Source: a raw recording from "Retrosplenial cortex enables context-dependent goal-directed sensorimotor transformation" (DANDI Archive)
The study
Thirsty head-fixed mice learn to lick for water within 1 s of a 3 ms deflection of one whisker, rewarded in only one of two background noises, which alternate every 20 trials. Licking after a 10 ms tone is always rewarded. The authors ask how context changes cortical activity between sensation and movement.

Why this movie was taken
It is one of many task sessions, not chosen for what it shows. Awake male mouse PB188, left dorsal cortex, widefield through the cleared skull; jRGECO1a (line inferred) brightens with population calcium; single cells are not resolved. One dF/F panel, grey scale -3.2% (black) to +7.6% (white), relative to each pixel's 25th percentile in the clip. Anterior right, lateral up, midline at the bottom; the top right corner is outside the brain. Pixels 27.8 µm. 29.85 s, 200 frames, each averaging 15 raw frames (100 Hz), so about 0.15 s apart; smoothed. No haemodynamic, motion or bleaching correction. Events: 2.9 s whisker deflection in brown noise (unrewarded), no lick; 16.1 s tone in pink noise (whisker-rewarded), first lick about 17.1 s, water; 26.9 s no-stimulus trial, no lick. No laser is listed; the noise switch time and other movements are not given.

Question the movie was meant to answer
Does cortical fluorescence change around the whisker, tone, lick and no-stimulus events, and if so where and when?

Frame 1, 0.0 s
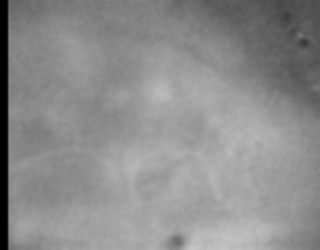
The dorsal cortex of an awake mouse is already active before any listed event, as expected in a brain that is never silent between trials. The field runs from visual and retrosplenial cortex at the back, through somatosensory cortex laterally, to motor and frontal cortex in front. jRGECO1a reports calcium entering neurons as they fire, so each pixel pools many cell bodies and much neuropil.

In other work, a whisker deflection travels through brainstem and thalamus to the barrel cortex on the opposite side, then to secondary somatosensory and whisker motor cortex. Tongue and jaw motor areas join when the animal licks. The task asks how background noise gates that path: the first whisker deflection, at 2.9 s, comes in the unrewarded noise, whereas the later tone always predicts water.

Now most of the cortex sits a few percent above its own low-activity reference, while the non-brain corner is nearer to it. Signal is slightly higher in frontal cortex and along the anterior midline, with a small focus in lateral cortex, probably somatosensory. This may reflect arousal or spontaneous movement such as whisking. Faint vessel outlines warn that blood flow or brain motion also contributes.

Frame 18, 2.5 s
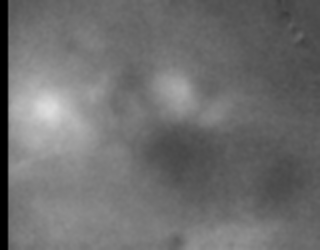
Before any stimulus, the cortex moves from broad activity to a lower, more regional state. Medial cortex, probably motor or hindlimb, rises briefly from about 0.2 to 0.5 s, then a frontolateral patch near 0.9 s, close to the expected tongue and jaw areas. A posterior region, probably visual cortex, then bursts, rising from about 1.2 s to nearly 7% at 1.4 s and falling back by 2.0 s. This looks like a changing set of local activations rather than one clear travelling wave.

Between 1.7 and 2.5 s, frontal and medial cortex falls toward its reference while the non-brain corner barely changes, so dimmer illumination is unlikely. The posterior region rises a second time, and it and a lateral, probably somatosensory, patch stand out at 2.5 s. Fewer neurons are probably firing together in front, perhaps as arousal or movement subsides, though the fading vessel outlines mean blood volume or brain motion may contribute.

The whisker moves only at 2.9 s, so these foci are not evoked by it. Any response must be judged against this uneven, shifting baseline.

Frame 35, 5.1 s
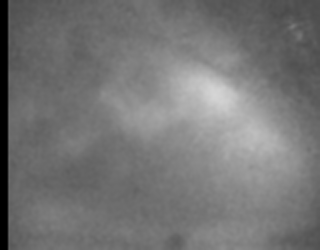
The whisker deflection at 2.9 s lands on a cortex already sinking into a local low-activity state, and fast bursts soon follow. At 3.0 s a small focus appears at the expected position of the stimulated whisker's barrel area, within a broader rise of posteromedial cortex; the focus is gone by 3.3 s. This fits a brief sensory volley, although one trial cannot prove it. In other work, whisker excitation passes from barrel cortex to secondary somatosensory, whisker motor and anterior lateral motor cortex, while tongue and jaw areas are suppressed in trained mice that lick [PMC8285666].

At about 3.2 s a strong focus fires farther forward, probably in face somatosensory cortex, together with an anterior lateral, probably motor, patch. Both are low again at 3.3 s, and the face focus fires even more strongly, to above 6%, at 3.6 s. The anterior patch could be a relayed response, but the face focus lies off the whisker path and repeats, so movement or spontaneous activity is as likely. Lateral and frontal tissue was already falling before the deflection, so the troughs at 3.0 and 3.3 s cannot simply be called suppression by it. Posterior cortex stays high at 3.0 s, then falls by 3.9 s.

Shallower troughs come and go until 4.7 s. From 4.8 s a lateral-to-frontal band, in orofacial sensorimotor cortex, rises and is still strong at 5.1 s. About 2 s after the deflection and without a lick, it probably reflects unlisted movement or a spontaneous arousal shift.

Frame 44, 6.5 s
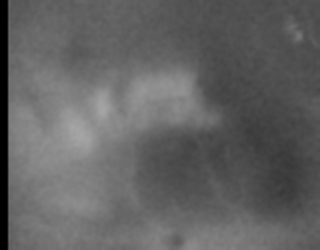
The lateral sensorimotor cortex fires two further large bursts, then the front of the cortex falls quiet. The band seen at 5.1 s shrinks to a lateral focus by 5.4 s. At 5.6 s a focus in the orofacial part exceeds the top of the scale, with a second peak in frontolateral, probably motor, cortex and an extension backward through somatosensory cortex. Their joint rise suggests sensory and motor areas recruited together, perhaps by an unlisted face or forelimb movement. No stimulus or lick is listed here.

This burst spreads by 5.7 s and has largely collapsed by 6.0 s. At about 6.2 s the orofacial focus fires again, nearly as strongly, with frontolateral, posterior somatosensory and visual-parietal spots, and it is gone one frame later. The non-brain corner changes little, and so fast a sequence fits neurons starting and ceasing to fire together better than blood-volume change.

By 6.5 s, frontal and medial cortex form a trough, while a lateral patch rises again and posterior foci, probably visual or parietal, persist. The patch's sharp front and medial edges suggest that neighbouring areas, probably somatosensory and motor, are now in opposite states.

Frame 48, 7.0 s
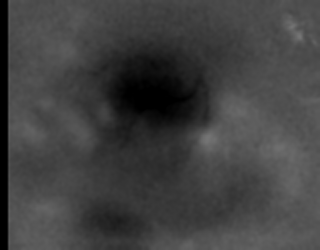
The lateral, probably somatosensory, cortex fires another brief burst, and activity then appears farther forward. Its broad patch tightens into an intense focus at 6.6 s that is mostly gone by 6.8 s, when a frontolateral band, probably motor cortex, and a small spot behind it light up. This order fits excitation passing from sensory to motor areas, a route known from other work, though a common input with staggered delays could look similar. No stimulus is listed, so movement or spontaneous activity is likely.

The frontal band fades by 6.9 s, and by 7.0 s the burst site reaches the bottom of the scale. A second trough opens in posterior medial cortex, probably retrosplenial, while posterior activity wanes. Recruited inhibition or a shared pause in firing could silence the lateral neurons, but so steep a fall is fast for jRGECO1a clearance, and the sharp vessel across the trough means blood or motion may deepen it.

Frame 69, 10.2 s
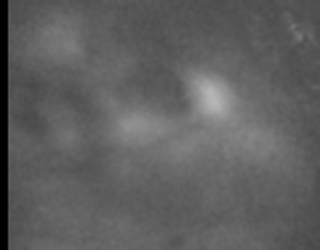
Lateral, frontal and posterior cortex now take turns bursting and falling silent, with no listed stimulus or lick. At 7.2–7.5 s posterior, probably visual, cortex drops from raised activity to the bottom of the scale. Meanwhile the lateral somatosensory tissue that was silent at 7.0 s fires a compact focus at 7.4 s, and a frontolateral band, probably motor cortex, is strongest at 7.5 s as that focus falls. This repeats the somatosensory-then-frontal order seen at 6.6–6.8 s, but frontal cortex was already rising with the focus, so a common input remains possible.

By 8.1 s the frontal band is at the bottom of the scale. A lateral somatosensory focus fires beside it from 8.4 to 8.7 s and is gone by 8.9 s; by 9.2 s the two troughs have merged. In these cases the trough occupies the tissue that just burst. Strong firing may recruit inhibition or adaptation that briefly silences the local network, though a few examples in a constantly fluctuating cortex cannot establish this, and blood or motion may deepen the drop.

At 9.3 s frontolateral cortex rebounds within one frame. The remaining troughs have filled by 9.9 s, when the lateral somatosensory focus fires again, and by 10.2 s most of the cortex is higher, with foci near the sensory–motor border and behind it. Returning arousal or unlisted movement could explain this broader recovery.

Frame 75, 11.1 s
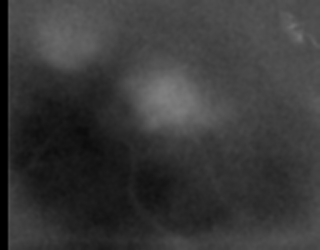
The somatosensory cortex fires two strong bursts about 0.4 s apart while posterior and medial cortex falls silent. Activity near the sensory–motor border at 10.2 s gives way to a slightly more posterior focus that peaks at 10.5 s, with weaker frontal and posteromedial activation. The focus broadens and weakens by 10.7 s, then the same region peaks again at 10.9 s with a frontal extension. In other work, quiet wakefulness brings slow synchronous fluctuations to sensory cortex; that could explain the repeat, as could rhythmic unlisted movement.

From 10.8 s a trough deepens across posterior and medial cortex, probably visual–parietal and retrosplenial. By 11.1 s it is very deep, while the somatosensory focus, though fading, and a posterolateral patch stay above it. Most of this silent tissue had only weak activity beforehand, so local fatigue after a burst cannot be the general cause suggested earlier. Withdrawn shared excitation, perhaps with falling arousal, is likelier, though the vessel outline again allows a blood or motion contribution.

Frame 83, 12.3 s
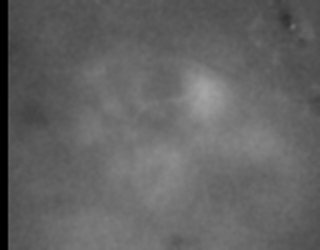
The posterior medial cortex swings from silence to a burst and back, before a longer-lasting sensory–motor focus takes over. By 11.3 s the trough has reversed into a strong medial band, probably retrosplenial cortex, as if its neurons resumed firing together. This band fades by 11.6 s, and a narrow trough occupies much of the same tissue at 11.7 s, largely refilled by 11.8 s. The lateral somatosensory tissue that burst at 10.9 s is itself in a trough at 11.4 s. In both places a burst precedes local silence, so adaptation or recruited inhibition remains possible beside withdrawn excitation, with blood or motion perhaps adding to the dips.

A focus near the sensory–motor border, probably orofacial cortex, grows from 11.6 s, is strong by 11.8 s and persists at 12.3 s, with a weaker frontal motor patch. The somatosensory tissue just behind it stays lower. By 12.2–12.3 s activity rises across most of the cortex, suggesting arousal or unlisted movement; the changing bright and dark flecks at the brain's edge hint that tissue shifted too.

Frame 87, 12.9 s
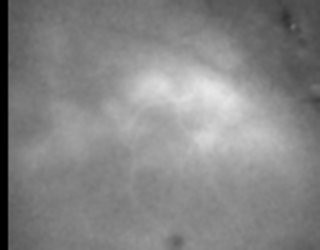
The cortex moves into a broad active state, with sensory and motor areas firing together in two pulses. The focus near the sensory–motor border spreads into frontolateral, probably motor, cortex by 12.4 s, and both are strong at 12.6 s. The somatosensory tissue behind it joins this first pulse more weakly. They weaken at 12.8 s while a posterior band, probably visual–parietal, keeps rising, so a simple dimming of illumination cannot explain the dip.

At 12.9 s the border region fires strongly again. The somatosensory tissue behind it now forms a separate focus as strong as the border, and a smaller one appears medially, perhaps in limb sensorimotor cortex. Because the border focus lies close to tongue and jaw somatosensory cortex, the sequence is better read as orofacial cortex leading and neighbouring face areas joining than as motor before sensory. Movement-related feedback from the body or shared input could produce it.

Most other cortex also climbs, far more than the non-brain corner, supporting rising arousal or unlisted movement, perhaps of whiskers or face. No stimulus or lick is listed here. The sharper vessel outlines show that blood or motion still contributes.

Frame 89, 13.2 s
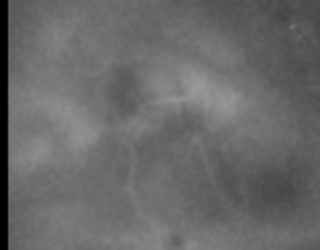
The broad active state lapses within about 0.3 s. At 13.1 s the border region and the small medial focus have weakened and frontolateral cortex has eased, while the somatosensory focus behind them tightens and stays strong. By 13.2 s all of these have fallen together to less than about half their earlier level, leaving a modest border and frontolateral patch and posterior foci, probably visual–parietal, that hold up as the rest falls. The somatosensory tissue holds out for only one frame more, too little to say that sensory and motor areas leave the state separately.

The new troughs lie just behind the somatosensory focus, medial to the border patch and in medial frontal cortex, not mainly at the strongest burst sites. Local adaptation alone therefore explains them poorly; lost shared excitation, as arousal or an unlisted movement ebbs, or inhibition spreading around the bursts is likelier.

The non-brain corner dims less than the cortex. Vessels, which carry no indicator, now stand out against the falling tissue; this fits a neuronal decline, though blood or brain motion may exaggerate it.

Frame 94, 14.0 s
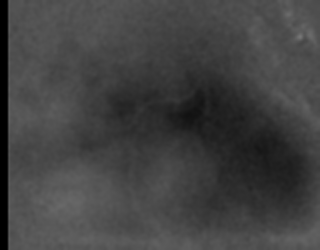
The lull proves brief: by 13.3 s lateral somatosensory and frontolateral, probably motor, cortex fire together in one of the strongest bursts so far. They then fade separately. The somatosensory part outlasts its partner at 13.5 s and then spreads backward and medially, while a compact frontolateral focus recovers at 13.7 s.

Silence shifts too. Medial cortex, probably limb sensorimotor, is low while its lateral neighbour bursts, then rises at 13.8 s as the burst tissue dims and posterior cortex forms a very deep trough. By 14.0 s posterior cortex has largely refilled and the trough spans the sensory–motor border and frontal cortex. Inhibition around the burst could explain the medial opposition; the later trough may reflect adaptation or withdrawn excitation.

The shifted flecks at the brain's edge suggest motion, perhaps exaggerating these fast swings. No listed stimulus or lick accompanies them.

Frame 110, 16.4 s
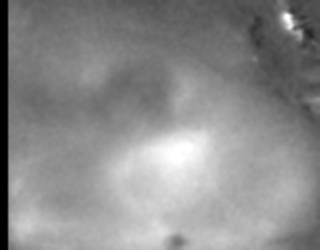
The tone at 16.1 s is followed by a response in probable auditory cortex and then a cortex-wide surge, arriving after another cycle of local bursts and silences. A compact face somatosensory focus fires at 14.1 s; by 14.4 s posterior, lateral somatosensory and frontolateral cortex are low while medial cortex stays higher. At 15.2–15.3 s the somatosensory focus fires beside a frontal and medial trough, and by 15.6 s that same tissue is at the bottom of the scale, again fitting recruited inhibition or adaptation.

Just before the tone the somatosensory trough is shrinking but most cortex remains low. At 16.2–16.3 s, 0.1–0.25 s after tone onset, a lateral posterior patch at the expected position of auditory cortex rises by about 2.6%, more than elsewhere, while visual cortex does not rise. By 16.4 s nearly all cortex is far higher, with a medial peak, probably limb sensorimotor cortex, exceeding the scale, while the recently silent somatosensory patch lags.

The sequence fits a sound response followed by tone-evoked arousal, movement preparation or an unlisted body movement. The first lick comes only at about 17.1 s, so recorded licking cannot drive it. Strong disturbance at the brain's edge points to motion, which may inflate the broad rise more than the local auditory one. One trial cannot prove that the tone caused it.

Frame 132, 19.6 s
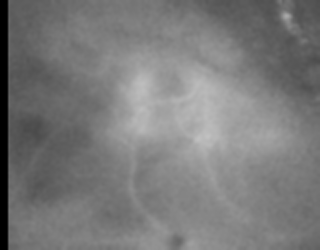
The tone-trial surge becomes a sustained, multi-area active state that outlasts lick onset, then winds down. The medial patch, probably limb sensorimotor cortex, is off the top of the scale by 16.5 s, well before the first lick at about 17.1 s. A posteromedial focus, probably retrosplenial cortex, follows from 16.8 s, and one near the expected tongue and jaw somatosensory area grows to exceed the scale at about 17.2–17.3 s, just after lick onset. Sensation and movement of the tongue and jaw probably contribute to this last focus. Auditory cortex has already dropped back by 16.8–17.1 s, so the areas do not all stay high together.

The medial patch eases, then exceeds the scale again at 17.4–17.7 s. A patch that peaks both before and after lick onset suggests body or forelimb movement, alongside reward and arousal, rather than licking alone.

By 18.0 s activity has dropped across most areas, but the medial patch fades without the deep trough that followed some earlier bursts. Perhaps the engaged brain suppresses that cycling; in other work, movement replaces large slow fluctuations with smaller, faster ones [PMC6331430]. Posterior, probably visual, cortex rises to about 5% at 18.5–18.6 s, then is low by 19.6 s, when sensory-motor cortex recovers moderately. Vessels now brighter than nearby tissue show that blood or motion still contributes.

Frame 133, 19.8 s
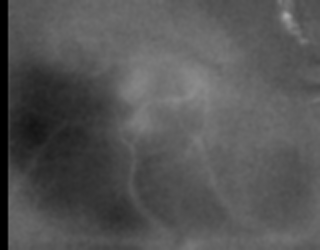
The active state that followed the tone and lick gives way to a cortex-wide drop within about 0.15 s, and deep local silence returns. Frontal, probably motor, cortex loses most of its elevation and the sensory-motor foci weaken. Posterior cortex, probably visual-parietal and part of retrosplenial, was already low at 19.6 s and now falls well below its reference. The trough has a fairly sharp border with somatosensory cortex, where modest foci persist, while the most posteromedial strip stays higher.

This is the first deep trough since the tone, about 2.7 s after the first lick. It fits the guess that engagement had been holding off such silences, and that arousal or licking-related movement is now subsiding. The posterior tissue last fired strongly at 18.5–18.6 s, more than a second earlier, and then faded in steps, so withdrawn shared excitation may explain its silence better than local adaptation, without excluding it. The non-brain corner barely changes, arguing against dimmer illumination, but so abrupt a fall is fast for jRGECO1a, and motion or blood may exaggerate it.

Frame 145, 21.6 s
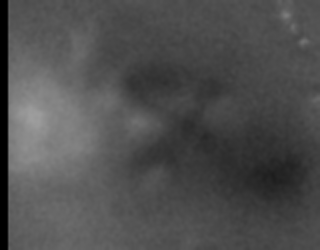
The cortex returns to alternating silence and bursting, and the front-back balance of 19.8 s reverses. Posterior cortex does not stay silent: it refills to about 2% by 19.9–20.0 s and falls into a deep trough again at 20.1 s, a swing completed within 0.3 s, while medial frontal cortex is low. By 20.4 s posterior cortex has largely refilled while the somatosensory and sensory-motor border tissue falls silent. Part of that tissue fires as a compact focus by 20.7 s.

At 21.0 s posterior, probably visual-parietal, cortex bursts along with an arc through somatosensory into frontal, probably motor, cortex. The arc soon breaks up: frontal cortex is already in a trough at 21.3 s, and the remaining somatosensory focus has become a trough by 21.6 s. Posterior activity instead stays high for the whole 0.6 s.

Silence followed by burst and silence again suggests that local networks recover excitability while paused, then shut down through adaptation or inhibition. The longer posterior activity suggests a separate drive, perhaps visual or arousal-related. No listed event explains the cycle, and the nearly steady non-brain corner argues against illumination, though blood or motion may contribute.

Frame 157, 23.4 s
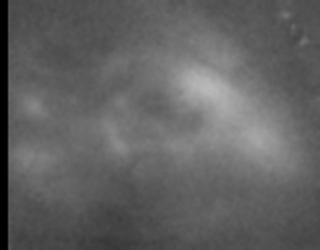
The cortex goes through one more deep, shared silence and then recovers into a strong sensory-motor burst. Posterior, probably visual, cortex loses its long elevation abruptly: it is at its reference by 21.8 s, with a deep trough in posteromedial, probably retrosplenial, cortex, just as two foci fire in somatosensory cortex and near the sensory-motor border. These weaken by 21.9 s and both have given way to troughs by 22.2 s, while medial frontal cortex refills.

At 22.4–22.5 s posterior and lateral somatosensory cortex are deeply silent together. Each had burst earlier, but at different times, so a shared loss of excitation probably adds to local adaptation. Medial cortex stays higher and the non-brain corner changes little, arguing against dimmer illumination.

Both troughs largely refill by 22.8 s, and posterior and somatosensory foci rise by 23.1 s. By 23.4 s the strongest firing lies farther forward, in a band from the sensory-motor border into frontolateral, probably motor, cortex, as posterior activity weakens. Sensory-to-motor spread or unlisted face movement could explain this; no stimulus or lick is listed. Changed flecks at the brain's edge suggest some motion.

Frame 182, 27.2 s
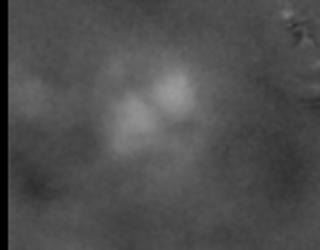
The cortex enters the no-stimulus trial (26.9 s) still fluctuating, and 0.3 s into it activity is falling. A broad sensory-motor burst at 23.6 s wanes in front by 24.0 s, when a trough opens in medial sensorimotor cortex and posterior, probably visual-parietal, and somatosensory foci are high. By 24.2 s the somatosensory focus has become a trough, which persists as a very strong burst runs from the sensory-motor border into frontolateral, probably motor, cortex and the medial trough tissue at 24.6 s. By 25.2 s the burst has collapsed, with its deepest dip near its former peak, again fitting recruited inhibition or adaptation.

Lateral somatosensory cortex fires again from 25.4 s, with a border focus at 25.7 s. Somatosensory and posterior cortex are broadly active by 26.6 s, and posterior cortex bursts at 26.7–26.9 s, before or at the trial's start, so spontaneous arousal or unlisted movement is likely. By 27.2 s posterior activity has gone and only two somatosensory foci stand out, with frontal and posteromedial cortex low. At the same delay after the tone, nearly all cortex had risen; this modestly supports a tone-related surge, though single trials and different baselines limit the comparison. Disturbed flecks at the brain's edge suggest motion.

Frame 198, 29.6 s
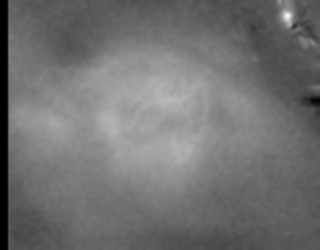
The cortex leaves its burst-silence cycling and climbs into a broad active state, with no stimulus or lick listed. Posterior, probably visual-parietal, cortex is in a trough at 27.3 s and again, more deeply, at 27.6 s, largely refilling by 27.9 s. That tissue had burst at 26.7–26.9 s, so local adaptation may contribute alongside withdrawn excitation. Meanwhile the more anterior of the two somatosensory foci fires its strongest burst, about 5%, at 27.4–27.5 s and has fallen to a small dip by 27.6 s.

From 28.4 s activity rises gradually across somatosensory, frontolateral and posterior cortex. Small somatosensory foci change place at 28.8 and 29.1 s, but by 29.6 s the elevation is broad and includes medial, probably limb sensorimotor, cortex, without deep troughs. Rising arousal or unlisted movement probably sustains shared excitation. The non-brain corner stays low for most of this, arguing against brighter illumination, but brightened vessels and disturbed edge flecks make blood and motion likely contributors to this slower rise.

Because a broad state arises without tone or lick, the tone-trial surge need not be specific to the task, though that one was much faster and larger.

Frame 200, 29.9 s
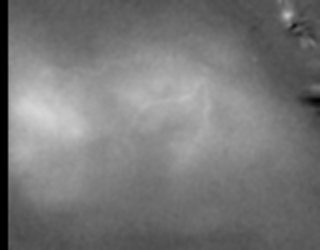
The posterior, probably visual, cortex fires a strong burst on top of the broad active state. Its weak activity at 29.6 s becomes a wide, intense focus by 29.7 s, which persists at 29.9 s, slightly narrower, with a weaker extension posteromedially. Meanwhile the small somatosensory focus just in front of it fades, and medial, probably limb sensorimotor, cortex drops to a moderate level, while lateral somatosensory and frontolateral cortex stay raised.

So rapid and regional a rise fits many posterior neurons firing together better than slow blood-volume change, although bright vessels show that blood or motion still contributes. The steady non-brain corner argues against brighter illumination. Visual input, running-related arousal or spontaneous activity could drive it; the listed events do not distinguish these. The sensorimotor decline leaves no deep trough, supporting the idea that the active state holds off burst-silence cycling. Like several earlier bursts, this one has no listed trigger, so event-linked responses need averaging over many trials.

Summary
The dorsal cortex alternates between local bursts, near-silent troughs and broad active states, as populations of neurons fire or pause together and jRGECO1a reports their pooled calcium. It begins broadly active (0.0 s), then breaks into regional activity. A small focus, probably barrel cortex, follows the whisker deflection at 3.0 s; face somatosensory and anterior lateral cortex then fire at 3.2 and 3.6 s. From 4.8 to 15.6 s, somatosensory, orofacial and frontolateral cortex repeatedly burst and sometimes fall silent afterward (10.2 s shows a border focus; 13.2 s, a brief lull). Recruited inhibition, adaptation or lost shared excitation could produce the troughs. After the tone, probable auditory cortex rises first (16.2 s), then nearly all cortex (16.4 s), which stays high through lick onset before winding down. Deep troughs return at 19.8 s and cycling resumes, with frontal and somatosensory silence beside posterior activity at 21.6 s. From 28.4 s a slower broad rise develops without a listed trigger, ending in a posterior, probably visual, burst (29.7–29.9 s). A calcium-insensitive control recording lacks the compact, fast foci but shows slower broad and medial changes with bright vessels, so blood and motion probably affect the broad rises most.

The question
Partly. Fluorescence changes around every event, but single trials on a shifting baseline cannot show that the events caused it. After the whisker deflection, a small focus appears at the barrel cortex position at 3.0 s and is gone by 3.3 s; the nearby trough began earlier, and the face and anterior lateral bursts at 3.2–3.6 s may be spontaneous. After the tone, auditory cortex rises within 0.1–0.25 s and almost all cortex by 16.4 s, before the first lick; a tone trial in another mouse shows the same order. The medial patch exceeds the scale at 16.4–16.7 s, before the lick, and again at 17.4–17.7 s; the tongue-jaw focus peaks at about 17.2–17.3 s, just after lick onset. In the no-stimulus trial, activity falls by 27.2 s, then rises from 28.4 s. With one whisker trial, context effects cannot be tested.

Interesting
1. Tissue that bursts is sometimes silent within about a second (7.0, 8.1, 15.6, 21.6 s), yet a posterior trough also forms without a strong preceding burst (11.1 s). Local inhibition or adaptation and withdrawn shared excitation may both act. Confidence is low: in lateral somatosensory cortex such silences follow about a third of bursts, hardly more than random fluctuations of the same speed would give. Posterior cortex shows the pattern more clearly here, but not in another recording of this mouse. Haemodynamic-corrected imaging with local electrode recordings could separate the mechanisms.

2. Deep troughs are absent from 16.2 to 19.7 s and from 27.8 to 29.9 s. Arousal may suppress the cycling, but confidence is low: the active state at 12.9 s gave way to troughs within about a second, and from 22.8 to 27.2 s bursts continue with only shallow dips. Pupil and face video over many trials would test it.

3. In the tone trial, medial, probably limb sensorimotor, cortex exceeds frontolateral cortex and does so first about 0.7 s before the lick. Body movement may accompany or precede licking; in another recording of this mouse the same patch rises strongly with edge disturbance but without a listed lick. Confidence is low to moderate, from one lick trial. Forelimb tracking, aligning activity separately to limb movements and licks, would test it.

